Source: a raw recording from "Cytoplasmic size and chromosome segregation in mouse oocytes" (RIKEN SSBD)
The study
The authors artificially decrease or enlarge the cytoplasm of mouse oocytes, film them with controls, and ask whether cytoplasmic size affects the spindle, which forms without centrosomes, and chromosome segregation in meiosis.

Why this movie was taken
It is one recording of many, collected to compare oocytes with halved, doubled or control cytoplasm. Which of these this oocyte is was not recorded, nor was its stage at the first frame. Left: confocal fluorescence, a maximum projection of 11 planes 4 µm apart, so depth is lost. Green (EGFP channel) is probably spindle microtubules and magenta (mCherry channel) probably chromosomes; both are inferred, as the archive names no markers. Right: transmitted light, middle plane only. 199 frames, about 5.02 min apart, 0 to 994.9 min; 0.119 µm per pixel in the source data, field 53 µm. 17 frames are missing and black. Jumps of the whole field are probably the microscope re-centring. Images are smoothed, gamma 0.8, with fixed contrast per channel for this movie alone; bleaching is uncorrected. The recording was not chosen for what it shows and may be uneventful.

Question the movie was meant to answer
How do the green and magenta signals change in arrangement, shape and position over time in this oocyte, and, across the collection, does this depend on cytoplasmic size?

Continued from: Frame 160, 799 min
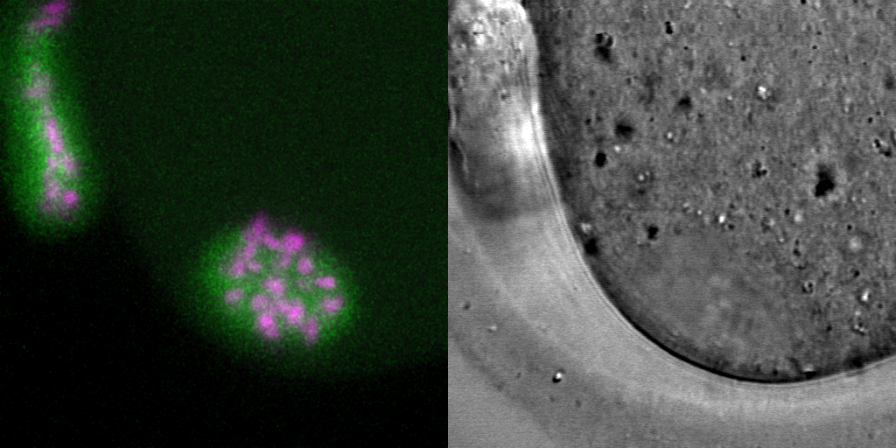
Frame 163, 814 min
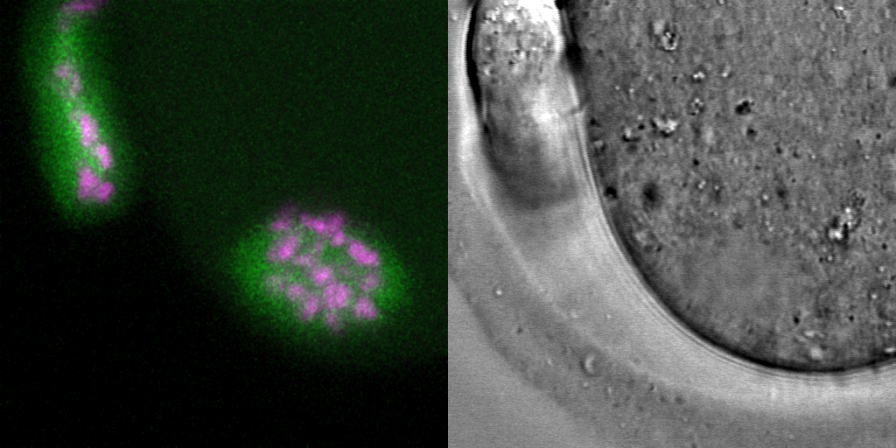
The oocyte remains in metaphase II, and its spindle has probably made another brief swing instead of settling. The dyads still form a disc about 15 by 13 µm at 804 min. By 809 min they narrow into a band about 11 µm wide, microtubules extend on both sides and the spindle lengthens from about 20 to 22 µm; by 814 min the disc has reopened and the outline is about 20 µm. The last nearly side-on view was 20 min earlier, but 5-min sampling cannot establish a regular rhythm. The dyads re-form similar patterns without parting, consistent with intact sister cohesion.

The large inclusion, now mottled as focus changes, has moved roughly 7 µm more toward the spindle side, mostly before 809 min. The spindle and polar body keep their positions relative to the cortex, so inward actin-driven streaming now looks likelier than the whole-oocyte rolling considered earlier, although the drive itself is unseen. The polar-body chromosomes remain condensed and strung out.

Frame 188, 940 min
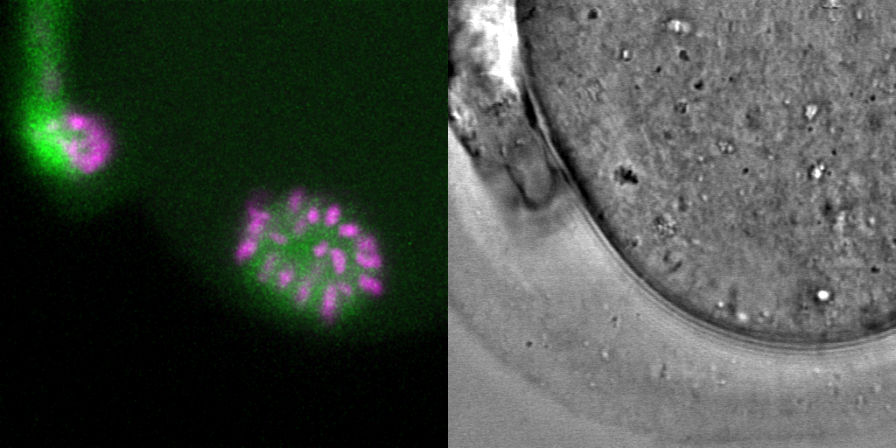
The oocyte remains in metaphase II while its first polar body gathers both microtubules and chromosomes. The oocyte's dyads stayed disc-like through 854 min, about 18–19 by 13 µm at most, formed a band on a 21–22 µm spindle from 874 to 920 min, then opened by 940 min into a similar 18–19 by 13 µm disc with little spindle beyond it. This longer swing between views probably reflects spindle turning; the belt, still 10–12 µm wide when side-on, remains looser than at 698 min. Over five hours without sister separation since about 623 min now makes arrest, probably through Emi2, the likely state.

In the polar body, microtubule-marker signal rose by about 60% from 814 to 935 min and condensed into a bright band, while the oocyte spindle's stayed level, so the tubulin is probably polymerising or concentrating there. The strung-out chromosomes moved toward the end nearest the spindle, mostly after 874 min, and by 930–940 min formed a ring-like group about 7 µm across beside the brightest microtubules, leaving faint chromatin behind. The group alternates between a hollow crescent and separate condensed bodies, so a turning ring of chromosomes fits better than a new nucleus. A rounded lobe now marks that end, and the visible polar body has narrowed, which fits either shrinkage or turning.

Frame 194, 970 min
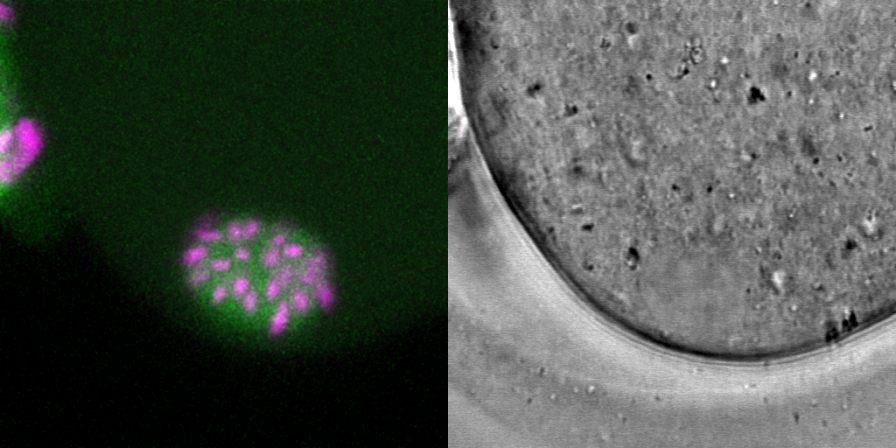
The oocyte remains in metaphase II with no sister separation, and its spindle stays close to pole-on for the whole half hour instead of swinging back. The roughly 20 bodies keep a disc about 18 by 12–13 µm, with microtubule signal among them and only a narrow fringe beyond, so cohesion and arrest appear to hold. The organelle-poor zone around the spindle becomes clear from 960 min, probably through a focus shift.

In the polar body, the gathered chromatin stays a ring of thick condensed clumps around a paler centre, roughly 7–9 µm across before the field edge cuts it off, with a short chain of bodies running into the bright microtubules beside it. Persistent clumping argues against orderly nuclear re-formation; a chromosome ring at one end of a spindle-like bundle or degenerative margination would fit. A second chromatin mass about 16–18 µm away, glimpsed at 955 and 970 min, is probably the group that had stayed apart at the far end since 613 min. Two masses joined by microtubules and faint chromatin could be an anaphase-like split, but with the far end out of view this is only a guess.

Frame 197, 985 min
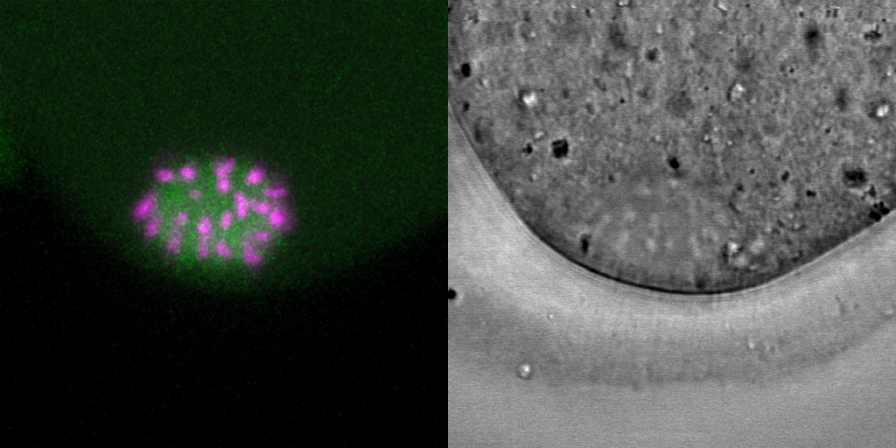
The oocyte remains in metaphase II, and its dyads still lie in a face-on plate without separating. Transmitted light now supports that view independently: at 975 and 985 min, many pale spots matching the dyads appear together in the organelle-poor zone. One middle plane could catch so many only if they lay in a shallow layer, so most have probably stayed near the equator rather than scattering in depth.

At 980 min several dyads look elongated in one shared, slanted direction, then become rounder by 985 min. A brief tilt of the spindle explains this better than a burst of pulling by microtubules. About 20 bodies remain distinguishable, consistent with intact sister cohesion. The plate measures about 19 by 12 µm, longer than the 16 by 12 µm disc near 800 min but the same as at 839 min. The plate is therefore not spreading steadily; an oval plate that was tilted along its length near 800 min would look shorter then, though slight broadening before 839 min is also possible.

The polar body is largely out of view, leaving the fate of its chromatin unresolved.

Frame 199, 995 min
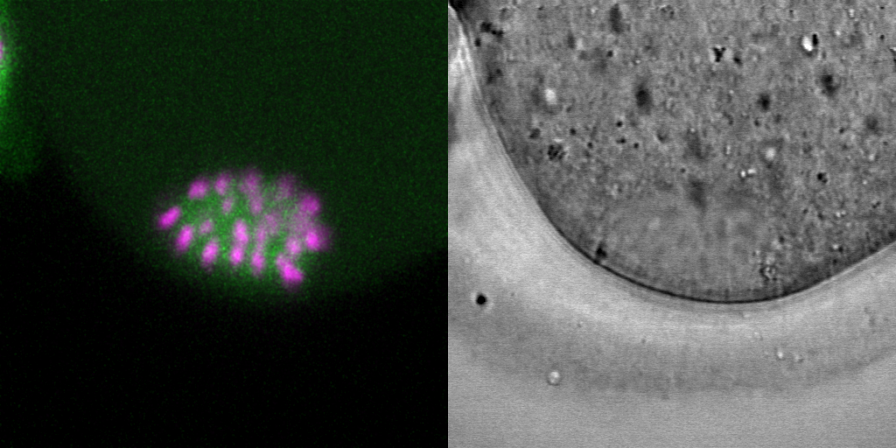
The oocyte ends the recording still in metaphase II, with its dyads in a tilted plate and no anaphase II. By 990 min many dyads again look elongated, and several stay so at 995 min, mostly on the side facing the cortex. This recurrence supports spindle tilt, although the directions are not identical: the dyads splay in a fan that narrows toward the oocyte interior. They may lie along fibres converging toward a tilted pole, or their arms may be pushed outward; kinetochores and individual fibres cannot be resolved.

Some bodies sit end to end, but these are probably overlapping neighbours, because the roughly 20 bodies do not part into two sets. The plate is about 20 by 12 µm, slightly longer than in any earlier face-on view, so any spreading during the arrest is small. With no sign of activation, lasting sister cohesion and an Emi2-type arrest remain the best reading.

The polar body's edge re-enters view with strong microtubule-marker signal and some chromatin, too little to settle its fate. The oocyte's size class also remains unknown.

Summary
This mouse oocyte matured from prophase I arrest to apparent metaphase II arrest, building two spindles around its chromosomes (both markers inferred). The nuclear envelope was gone by 20 min. Microtubules then grew beside and among the condensing bivalents, probably from acentriolar organising centres and chromatin, into a mass about 38 µm long by 166 min. Bivalents gathered from 191–211 min and formed a belt that tightened and loosened, tightest at 322–332 and 407–412 min, while the spindle shortened to about 27 µm. At 437 min the homologues were already parting, as expected when separase cleaves arm cohesin, on a spindle still parallel to the cortex; by 442 min they stood about 20 µm apart, the cortex bulged and the spindle was turning. A polar body formed, joined by a microtubule bridge that bent and then faded by 543 min. A second spindle was evident by 543–548 min, and its dyads had largely gathered by 583 min. They stayed near its equator until 995 min without separating, consistent with sister cohesion and an Emi2-type arrest, while the spindle apparently tilted repeatedly.

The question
This movie answers the descriptive half well, but not the size half. It shows one sequence: chromatin around the nucleolus (0 min), bivalents on a growing microtubule mass (126 min), a bipolar spindle and loose belt (251–377 min), anaphase I (437–442 min), two separated sets (to 487 min), a second spindle (548 min) and a metaphase II plate (698 min), later viewed obliquely or face-on (799, 995 min). No laggards were evident at 477 min, and roughly 20 later bodies fit normal segregation, but overlap and projection prevent a firm count. The early cortical arc fits a cell very roughly 70–80 µm across, the usual range for mouse oocytes (PMC4728387) and wider than two other recordings in the collection (about 55–60 µm). That argues against a halved oocyte, but a partial arc in one plane cannot establish the class, so any effect of cytoplasmic size cannot be judged here.

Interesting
1. Anaphase I began on a spindle parallel to the cortex, two bulges flanked a notch, and the spindle then turned. The bulge not used for the polar body became a chromatin-free body about 9 µm wide. In activated metaphase II eggs the second protrusion collapses instead (PMC8448345), and in another study of meiosis I protrusion likewise appeared only during anaphase (PMC6168559). One other oocyte in this collection also bulged twice and then rotated. The order of events is clear; the cause and detachment of the body are not. Actin, myosin and membrane labels, with laser displacement of one chromatin set, could test this.

2. The metaphase II spindle alternated between side-on and near pole-on views after about 700 min. Its plate is probably oval: about 19 by 13 µm when most face-on at 839 min and about 20 by 12 µm at 995 min, so tilting explains most of the change and any lasting broadening is small. Finer z-stacks with pole and kinetochore labels, with and without actin inhibition, would separate spindle turning from whole-oocyte rolling and dyad movement.

3. After about 814 min the polar body's microtubule signal rose by about 60% while the oocyte spindle's did not, and its strung-out chromosomes partly gathered into a condensed, ring-like group at one end by 930–940 min, with another mass left at the far end. An anaphase-like split, degeneration and rotation remain possible, and a new nucleus looks less likely; confidence is low. Lamin B, kinetochore and caspase reporters in a wider field could distinguish them.

